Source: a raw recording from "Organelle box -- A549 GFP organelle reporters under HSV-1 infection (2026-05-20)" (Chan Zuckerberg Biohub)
The recording: live A549 human lung adenocarcinoma cells, well B5, given mCherry-tagged herpes simplex virus 1 at MOI 3. Four panels of one field. Top left: GFP-tagged RPL36, a ribosome marker (maximum projection, which may not span the cells' whole depth). Top right: label-free phase reconstructed from brightfield, one plane. Bottom left: the virus's mCherry, which fills infected cells, one plane. Bottom right: Hoechst (DNA), one plane. Spinning-disk confocal, 0.349 µm per pixel; 8 frames, at 0, 3, 6, 9, 12, 15, 18 and 21 h after virus was added.

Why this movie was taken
It belongs to a collection pairing single organelle markers with infected or uninfected cells. For this marker there are 16 infected fields (well B5) and 9 uninfected fields (well A5); fields of one well may overlap and are not independent replicates. It was not chosen for what it shows and may be uneventful. Cells can move, divide or detach unseen between frames. Fluorescence is reduced in size, with gamma 0.7 and fixed contrast; the brightest parts can saturate. Bleaching, drift and focus are not corrected.

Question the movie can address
Do the ribosome marker, cell shape, virus signal and DNA stain change over 21 h after virus is added, and if so when and in which cells?

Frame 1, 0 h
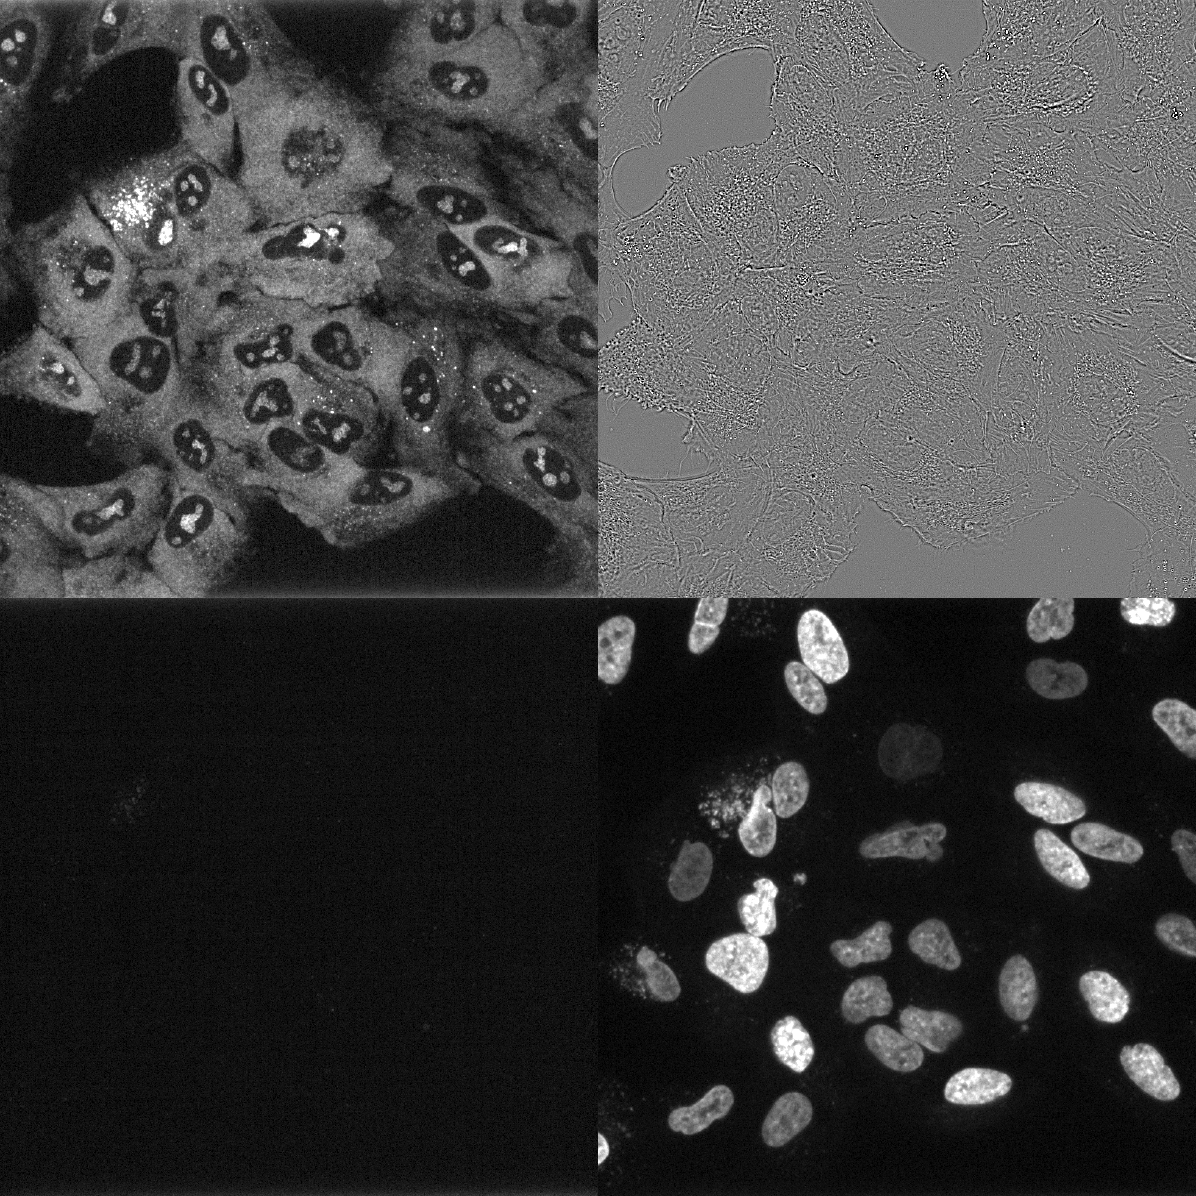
These A549 lung carcinoma cells are at the start of infection, with their ribosome-making machinery apparently intact. RPL36 is a large-subunit ribosomal protein: made in the cytoplasm, it is imported into the nucleus, assembled with rRNA into pre-60S particles in the nucleolus, then exported. The tagged protein shows both ends of that route, filling the cytoplasm and concentrating in several compact or lobed nucleoli per nucleus, while the nucleoplasm between them stays dark.

HSV-1 depends on these ribosomes. In other work, its capsids deliver DNA into the nucleus, viral replication compartments grow there and displace host chromatin and nucleoli, and host mRNA is degraded so that viral messages dominate translation. The movie asks whether RPL36 distribution changes as mCherry reports viral gene expression.

No cell yet shows cell-filling mCherry, as expected before viral genes have been expressed. Cells are flat and spread in a patchy monolayer with open gaps, and chromatin fills the nuclei, though some are lobed and Hoechst intensity varies widely. One cell carries a cluster of cytoplasmic granules bright in the RPL36 channel, matched in Hoechst and faintly in mCherry. Signal in all three suggests autofluorescent lysosomal material rather than infection, so these granules should not be counted as virus later.

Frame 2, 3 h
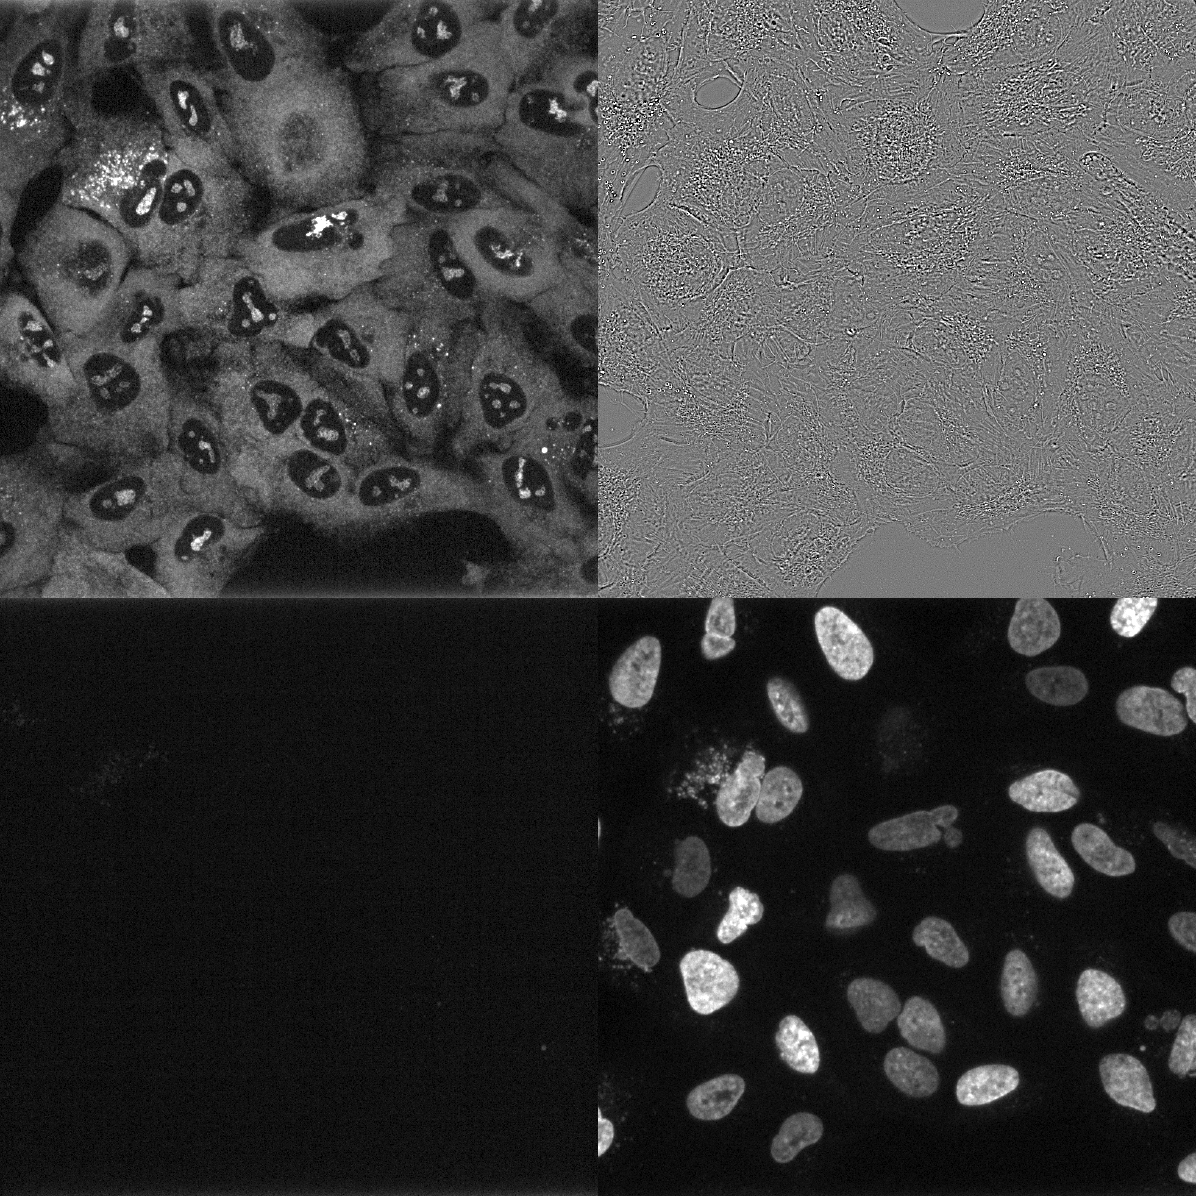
By 3 h the virus has not visibly taken over any cell. No cell is filled with mCherry, and most nuclei keep sharp, bright RPL36 nucleoli and full chromatin, so ribosome assembly sites look intact. Viral entry and immediate-early expression may still be under way: in other work these occur within the first hours, before enough reporter has been made and matured to see.

The cells are still motile, and their spreading edges have nearly closed the upper-left gap and narrowed the one on the left, while the lower gap remains.

Two cells differ. A cell at left now shows blurred, weaker nucleoli and a rounder outline. The large upper-centre cell, whose bilobed, Hoechst-dim nucleus already held only small, weak nucleoli at 0 h, loses still more nuclear-cytoplasmic contrast. This could be early stress or infection, but thickening, with cytoplasm overlapping the nucleus in projection, is equally plausible: some uninfected cells that stand tall have similarly soft nuclei.

A second granule-bearing cell at upper left again shows signal in all three channels, supporting autofluorescence.

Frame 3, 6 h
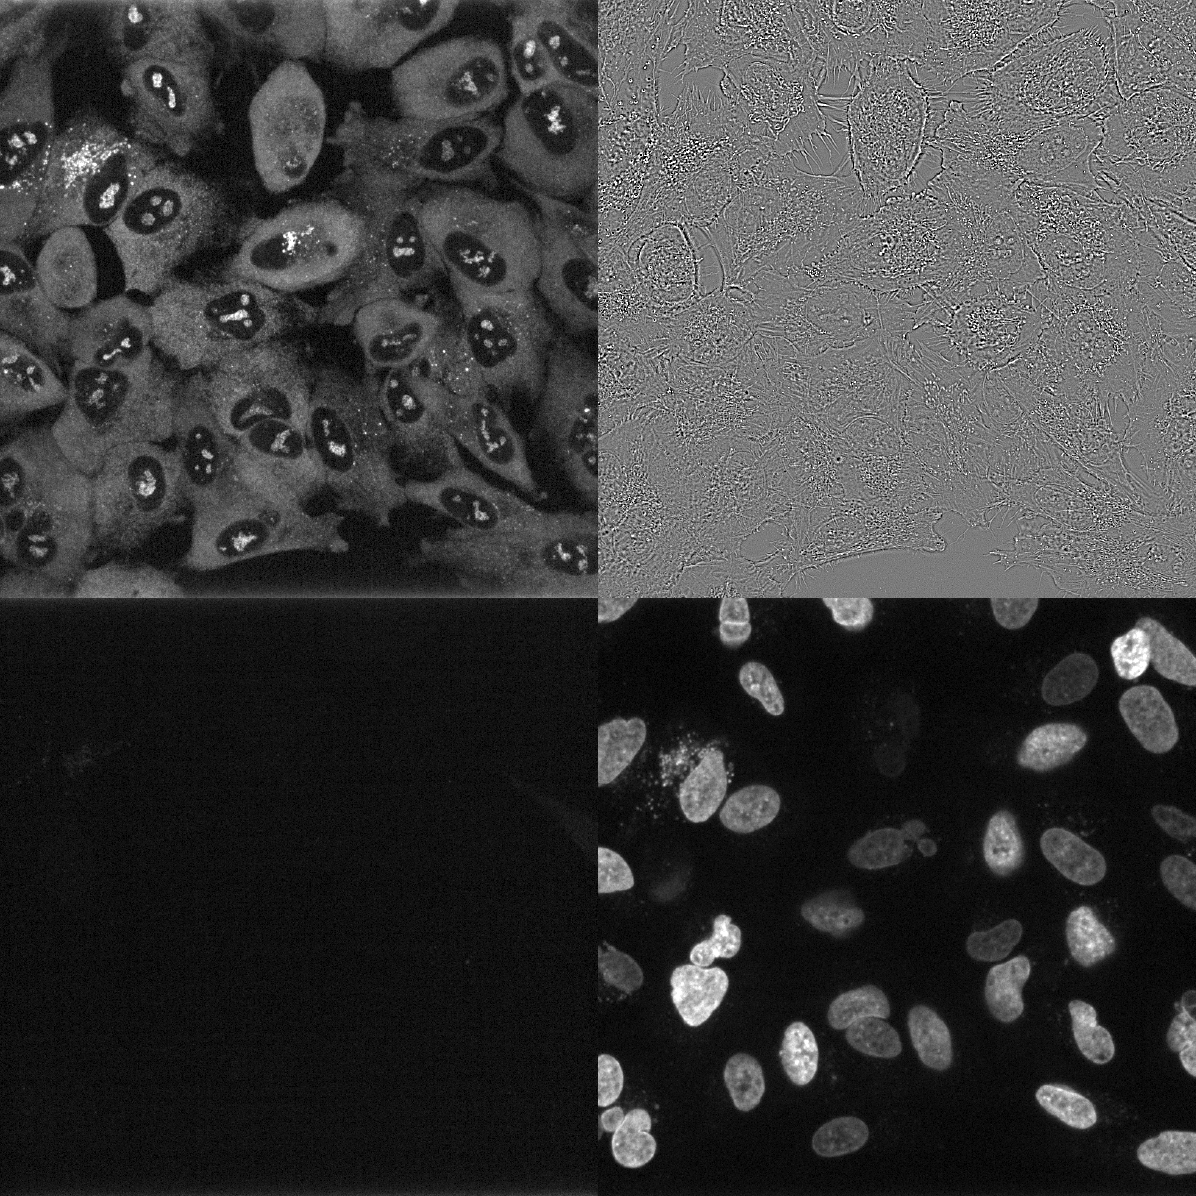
A few cells are now pulling in while most of the culture keeps its ribosome-assembly sites intact. The large upper-centre cell and the left cell flagged at 3 h have contracted into compact ovals, leaving gaps and, around the upper one, taut retraction fibres in phase; the granular central cell has also drawn in to a smooth oval but keeps a bright nucleolus. Cell tension has probably outrun adhesion. In the first two, RPL36 is nearly uniform, with only a small nucleolus-like remnant at the lower lobe of the upper cell's nucleus. Thickening would put more cytoplasm over the nucleus in projection and raise the nucleus out of the Hoechst plane, so neither RPL36 dispersal nor DNA loss can be concluded. No condensed chromosomes are visible, which gives no support for mitotic rounding.

Viral expression is probably just becoming detectable. A trace of mCherry, absent at 3 h, now outlines the contracted left cell, a cell at the top edge and, most clearly, an elongated cell at the right edge. The upper-centre and central cells show none, so for them early viral cytopathic effect and unrelated stress both remain possible.

Elsewhere, nucleoli stay bright and chromatin fills nuclei. Cells are still moving, narrowing the lower gap while new gaps open above.

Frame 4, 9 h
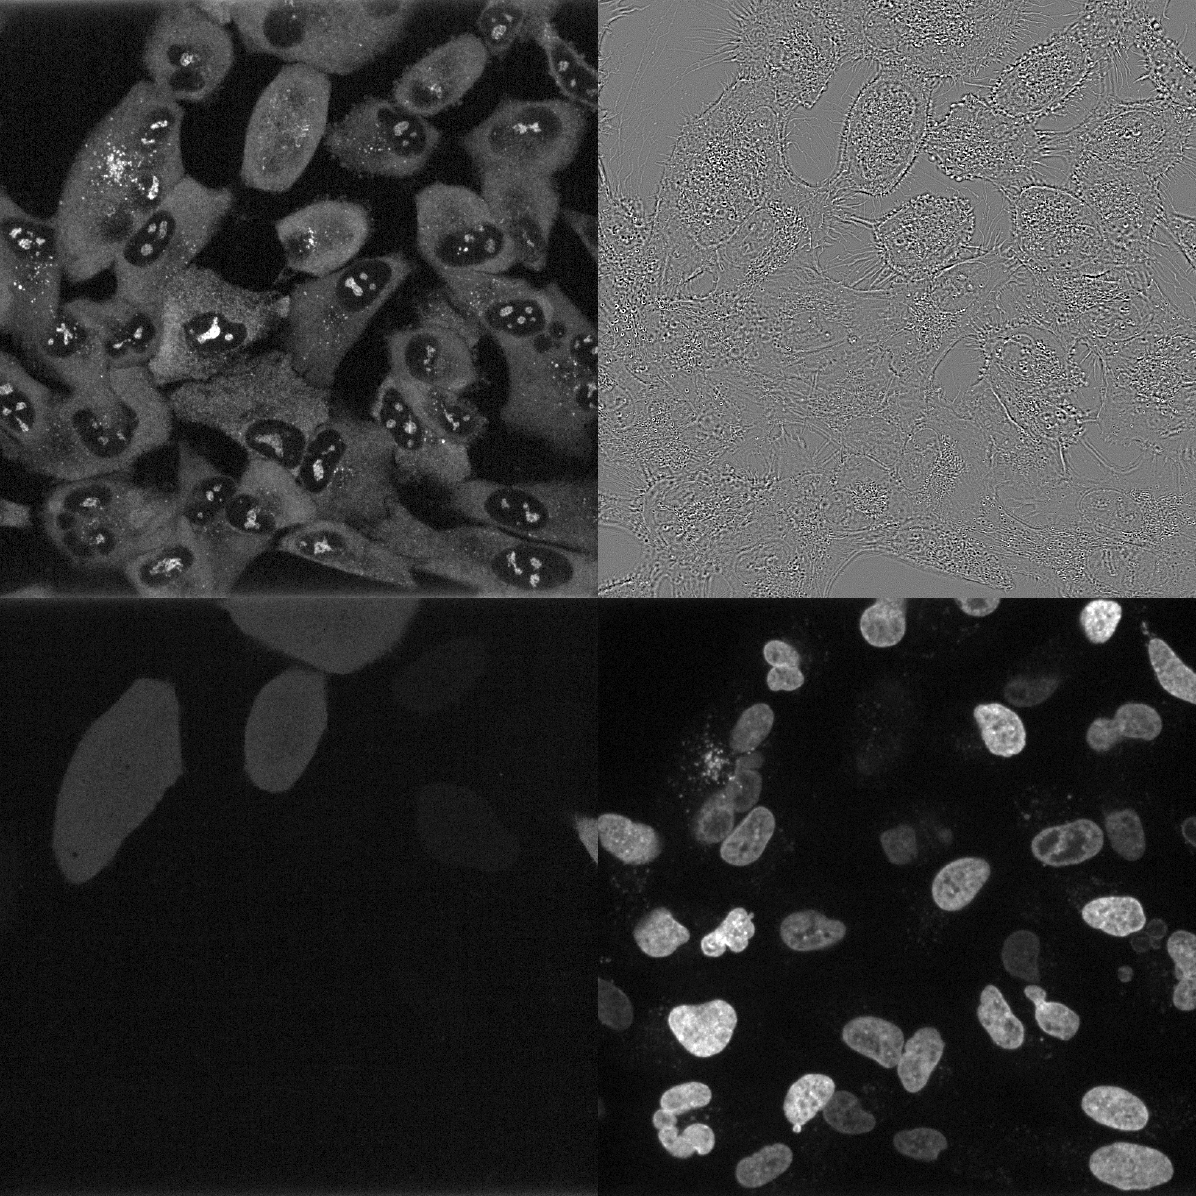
Viral gene expression is now visible in the upper part of the field. mCherry fills three cells clearly, including the upper-centre cell that contracted before it lit up, and two others faintly; a brighter patch at the right edge supports the haze seen at 6 h. For the upper-centre cell, infection is now the likelier explanation for its contraction, though its uniform RPL36 may still reflect thickness. Many upper cells have pulled in and opened gaps, but the granular central cell contracted without detectable mCherry, so cell shape and reporter need not change together.

In the faint right-hand cell, chromatin that was even at 6 h now forms a rim and central clumps around dark spaces. Viral replication compartments probably displaced it, although RPL36 nucleoli persist and may occupy some of that space.

The mCherry-filled granule-bearing cell now encloses three nuclei within one evenly filled outline. One has the two-part nucleolus of its former upper neighbour, one keeps a bright nucleolus of its own, and the third lacks a clear nucleolus, like the contracted left cell, which no longer exists separately. Virus-driven fusion is the likeliest explanation, with no brightness step crossing the shared cytoplasm, although the merger fell between frames and the left cell's identity is inferred. Lower cells remain mCherry-negative with bright nucleoli.

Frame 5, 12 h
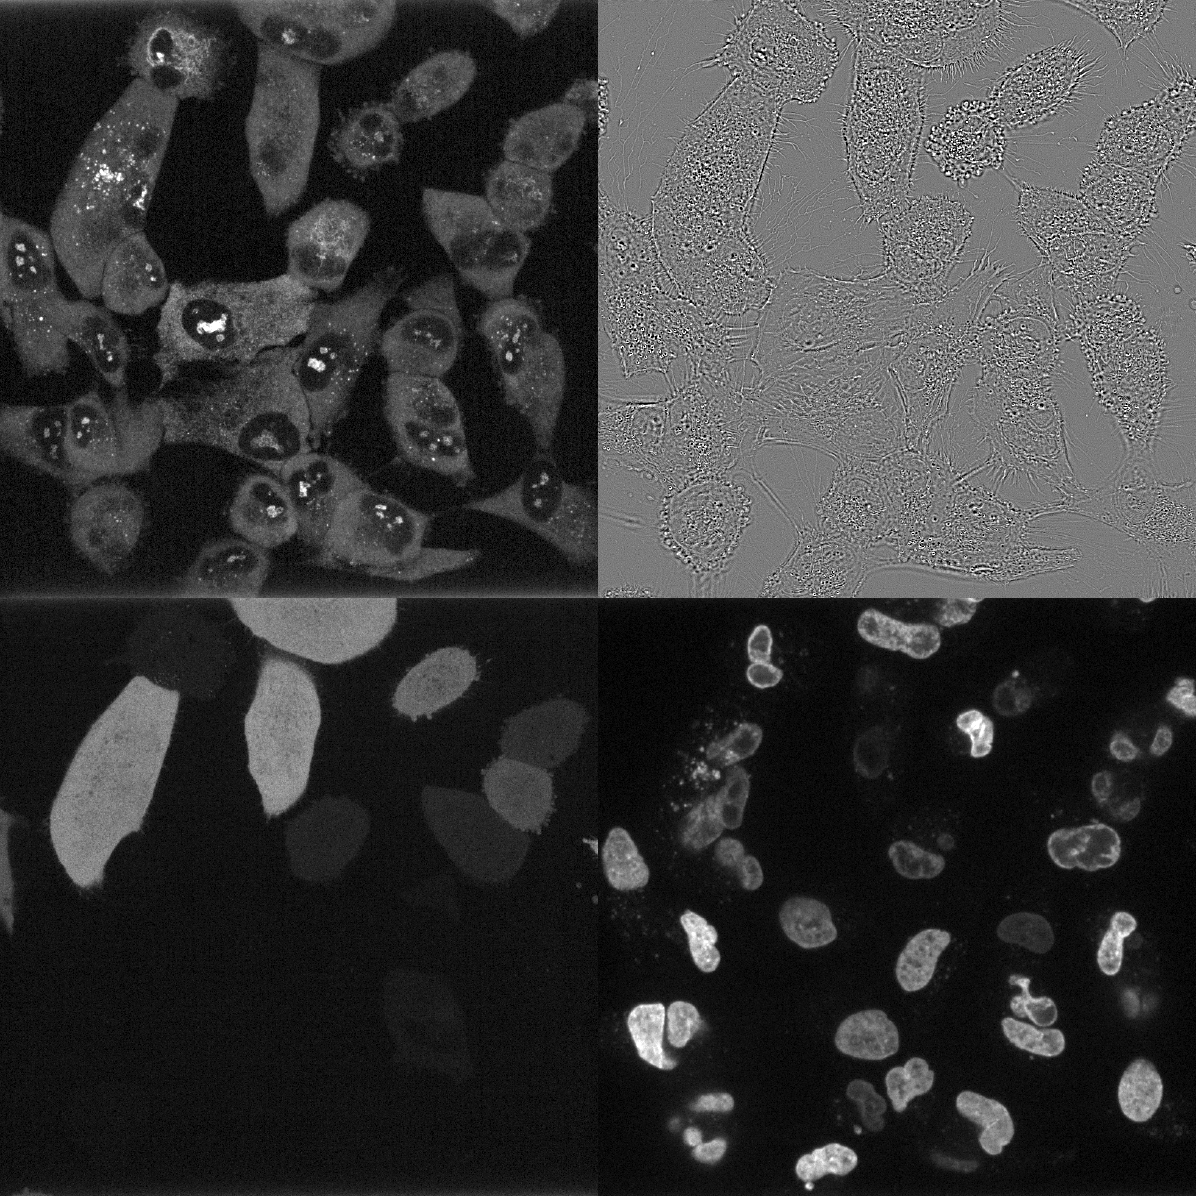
Infection is now advancing both in cells that already expressed viral genes and into cells that looked negative. mCherry has risen about 3.5-fold in the brightest upper cells, and faint signal appears in the central granular cell, which therefore contracted before its reporter became detectable.

Viral replication compartments probably explain the nuclear remodelling. The right-hand cell's nucleus has a sharper chromatin rim and larger dark spaces, while its RPL36 nucleoli have dimmed, suggesting disrupted nucleoli or reduced ribosome assembly. The top-left cell's nucleus has also hollowed with only faint mCherry, yet keeps a bright nucleolus, so chromatin displacement can precede nucleolar loss. Its RPL36 has meanwhile gathered into a bright rim around the nucleus continuous with a cytoplasmic mesh, probably ribosome-bearing endoplasmic reticulum and outer nuclear envelope, or RPL36 aggregating along filaments. In a very faint lower-right cell, a hollowed nucleus lies beside one with fuller chromatin and bright nucleoli inside one mCherry outline; fusion or overlap could explain the pairing.

Retraction now reaches the lower culture. A rounded lower-left cell carries a trace of mCherry. A blebbing upper cell with compact, bright chromatin shows none and may be dying. The flat central cells remain mCherry-negative, with bright nucleoli.

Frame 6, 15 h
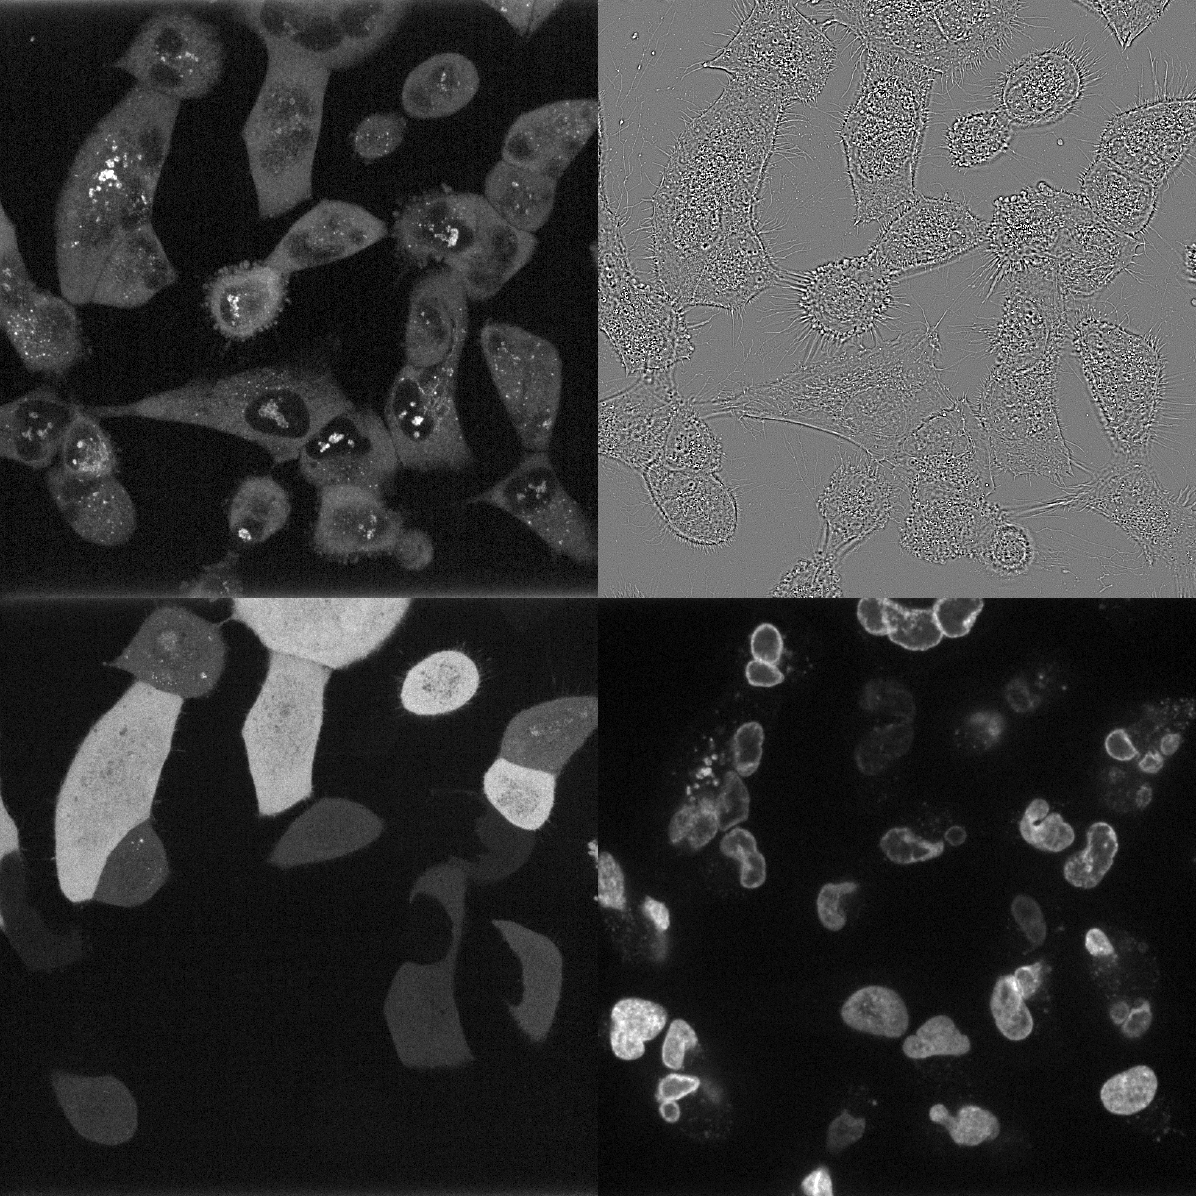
Viral gene expression is now spreading into the lower culture, while replication in the earlier-infected cells probably continues to remodel their nuclei. mCherry rises in the upper cells and in the lower-left cell that had rounded with only a trace at 12 h. It stays low in the right-hand cell, although that nucleus hollowed first, so reporter level does not track nuclear change from cell to cell.

In the top multinucleate cell and the top-left cell, chromatin now lines the nuclear edge and the bright RPL36 nucleoli are mostly gone. The top-left cell gives the order: chromatin hollowed first and the nucleolus faded later, probably as ribosome assembly failed. Its RPL36 mesh has also dispersed, while similar meshes now appear beside the lower-right nuclei and in a small cell above the lower-left one. Cytoplasmic RPL36 persists, so existing ribosomes may still serve viral translation.

Fusion is selective. The granule-bearing cell still shares one even mCherry fill among its nuclei, as do the lower-right pair, yet a sharp step separates it from its lower neighbour. The lower-right cell also surrounds a much darker cell with only a trace of signal.

A previously flat central cell has apparently rounded, still mCherry-negative with bright nucleoli. The blebbing upper cell has shrunk, gained a trace of mCherry and blurred its chromatin, through either defocus or decay.

